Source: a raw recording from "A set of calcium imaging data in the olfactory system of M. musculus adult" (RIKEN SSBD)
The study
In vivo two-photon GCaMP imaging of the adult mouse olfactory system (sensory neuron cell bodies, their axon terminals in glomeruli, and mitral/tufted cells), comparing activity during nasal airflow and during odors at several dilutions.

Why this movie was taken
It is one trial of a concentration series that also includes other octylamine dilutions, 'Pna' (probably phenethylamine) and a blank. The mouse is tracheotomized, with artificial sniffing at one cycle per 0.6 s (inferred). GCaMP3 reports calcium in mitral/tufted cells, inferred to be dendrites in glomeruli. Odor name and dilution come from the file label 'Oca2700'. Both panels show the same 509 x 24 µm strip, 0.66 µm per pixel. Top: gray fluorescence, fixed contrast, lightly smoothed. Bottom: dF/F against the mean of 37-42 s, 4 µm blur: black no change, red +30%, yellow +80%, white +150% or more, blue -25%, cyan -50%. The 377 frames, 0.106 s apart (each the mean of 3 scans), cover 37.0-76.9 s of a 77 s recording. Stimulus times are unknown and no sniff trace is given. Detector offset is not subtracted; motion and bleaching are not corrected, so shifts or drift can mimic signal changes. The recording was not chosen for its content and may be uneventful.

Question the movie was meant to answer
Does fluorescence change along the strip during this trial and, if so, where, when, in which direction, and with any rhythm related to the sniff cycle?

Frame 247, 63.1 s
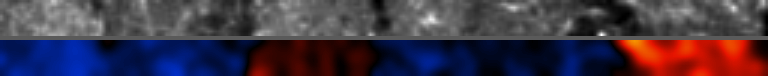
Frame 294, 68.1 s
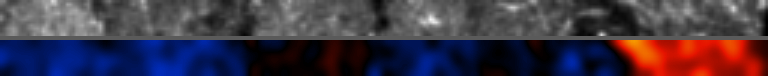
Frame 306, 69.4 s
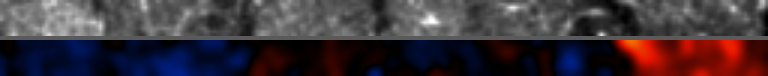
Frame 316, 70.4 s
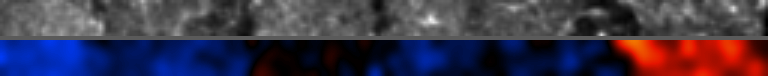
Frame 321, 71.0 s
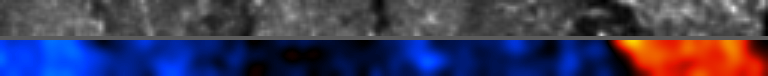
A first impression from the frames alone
After the odor, the responding glomerulus beats nearly opposite to its neighbours. Between 63.1 and 70.4 s its small swings crest when the end patch is in a trough (about +26% at 68.5 and 69.1 s, down to +17-19% at 69.3-69.4 s as others recover). In the blank trial these tufts are reported to beat in step with the rest, so the sign of the sniff-locked modulation seems to have reversed after octylamine. That would mean each air puff removes drive from these tufts, either by inhibition or by diluting retained odor. It uses the same logic as the late rise but was seen while airflow still ran, so it is a partly independent clue.

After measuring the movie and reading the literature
After octylamine, one glomerulus beats opposite its neighbours
In one trial, for about eight seconds after a weak octylamine odor, the glomerulus that had responded stayed bright and dimmed slightly with each artificial sniff just as its neighbours brightened, although before the odor it brightened with them; the cause was not tested.

First, the limits: one glomerulus in one trial. No repeat, sniff trace, receptor-terminal recording or focal measurement exists in these files, so the cause is untested.

The strip crosses several glomeruli whose mitral/tufted tufts brighten once per artificial sniff, every 0.6 s. The last one is the glomerulus that answers octylamine. Before octylamine 1:2700 it beats with its neighbours: 0 of 28 cycles are antiphase to reference patch D. During odor it rises to about +254% and leads D by 67 deg. Afterwards it stays near +73% and 12 of 12 cycles are antiphase (-156 deg [-170,-144], amplitude 7.1%). Other patches keep their phases. The result holds for three reference patches and with or without detrending. The first reader saw the event correctly, though the quoted levels were too low.

Processing cannot easily make it: scan averaging and excerpting act on all patches together, and the flip is in the gray panel. Lateral motion is about 0.02 pixel. A sharpness measure does follow the sniff, equally before and after, so axial motion is unlikely rather than excluded.

From about 70.1 s the neighbours stop beating and dim; I infer the airflow stops. This glomerulus instead rises from +66% to +122%. Slow and fast effects of flow thus share a negative sign, which disfavours simply delayed excitation. The inverted beat is strongest where most brightness is retained (r=-0.67). My reading is raised ongoing activity that each sniff suppresses (about 50%).

The reader's two causes, inhibition and dilution of retained odor, remain open. In octylamine 1:300 a beat of this size is absent: an injected one is recovered, yet only about 2% is found. That disfavours dilution, but 9 of 12 weak cycles lean antiphase, the neighbours are nearly silent, and the nose may be adapted. There the late rise also begins before the apparent flow stop, which counts against tying it to flow alone. PMC8059884 counts against lateral inhibition as the site.

The blank shows 0 of 12 antiphase cycles, Pna 1:300 1 of 12 and Pna 1:8100 4 of 12. The Pna-responding patch is not left bright, so it cannot show whether other glomeruli do this.

The probable source paper could not be read. The nearest opened is PMC6597857: inhalation-linked suppression, even by clean air, visible when ongoing activity is high. What remains new is the lasting switch from in-phase to antiphase in one glomerulus after an odor. Repeating 1:2700 with a sniff trace, odor sensor and receptor-terminal imaging would decide the cause.

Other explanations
1. Each sniff of clean air dilutes retained odor (about 27%). For: explains beat sign, late rise, and the link to retained brightness; incomplete clearance is noted in PMC6597857. Against: 1:300, nine times more odor, should show it at least as strongly and has about 2%. Weakened by possible adaptation there, and by the hint of inversion (9/12).
2. Phase-shifted excitation cresting about 260 ms after D (about 15%). For: phase moved to +67 deg during odor, and odor-evoked phase shifts are established (PMC7378796). Against: excitation should fall when flow stops, and R rises; the change is abrupt. Residual excitation plus a separate release from inhibition would evade this.
3. Motion (about 5%). Lateral sniff-locked shift is about 0.02 px. Axial motion was not measured. A sharpness measure does follow D (r=0.44 before, 0.48 after), which could mean focus or activity; it does not change when R flips. The sign changes in the same tissue while neighbours keep theirs, but R is then lit by newly bright structures, so an axial contribution is not strictly excluded.
4. Processing (about 2%). Averaging three scans and sampling 5.7 frames per cycle smooths amplitude and limits timing to about +-50 ms, but acts equally on all patches in a frame, so it cannot invert one. The 37-77 s excerpt hides nothing needed for the flip. The baseline division cannot change sign. No duplicate frames; negligible saturation. Detector offset changes % values, not sign.
5. Chance (about 1%): 12 of 12 cycles.

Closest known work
PMC6597857 (passages opened): nearest. Artificial inhalation and two-photon calcium imaging of mitral/tufted cells; some cells show phasic suppression at each inhalation of odor or clean air, visible when ongoing activity is high (clean air: 21 of 231 superficial tufted, 2 of 89 mitral cells); transients from incomplete odor clearance. What is left as new: one glomerulus switching from in-phase to antiphase after an odor and staying so for about 8 s.
PMC8059884 (passages opened): suppressive calcium responses nearly always match suppressed glutamate input; some inputs decay slowly after odor. Same class of suppression; no post-odor sign reversal in the passages read.
PMC7378796 (passages opened): odor-evoked phase shift in putative mitral cells, inhalation-linked hyperpolarization in putative tufted cells. Covers during-odor shifts, not this after-effect.
PMC6397952, PMC3610170, PMC3027679, PMC7335155: passages opened; concentration decrements, sniff-predicted glomerular activity, flow effects and receptor antagonism; no match in those passages.

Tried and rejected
Rejected: noise, filter choice and reference choice; lateral motion; duplicate frames and saturation; drift of the reference, since a sniff clock extrapolated from pre-odor D stays within 25 deg of D to 70 s. Not supported: a smooth continued phase advance. Withdrawn from my first draft: that the Pna-responding patch C shows this is no general after-effect. After Pna, C is not left bright and has a beat of only 0.3-1.1%, so it does not test the case. Likewise 1:300 is ambiguous rather than clean evidence against dilution. In the main movie C, mildly excited by octylamine, keeps its phase (0 of 12 antiphase).

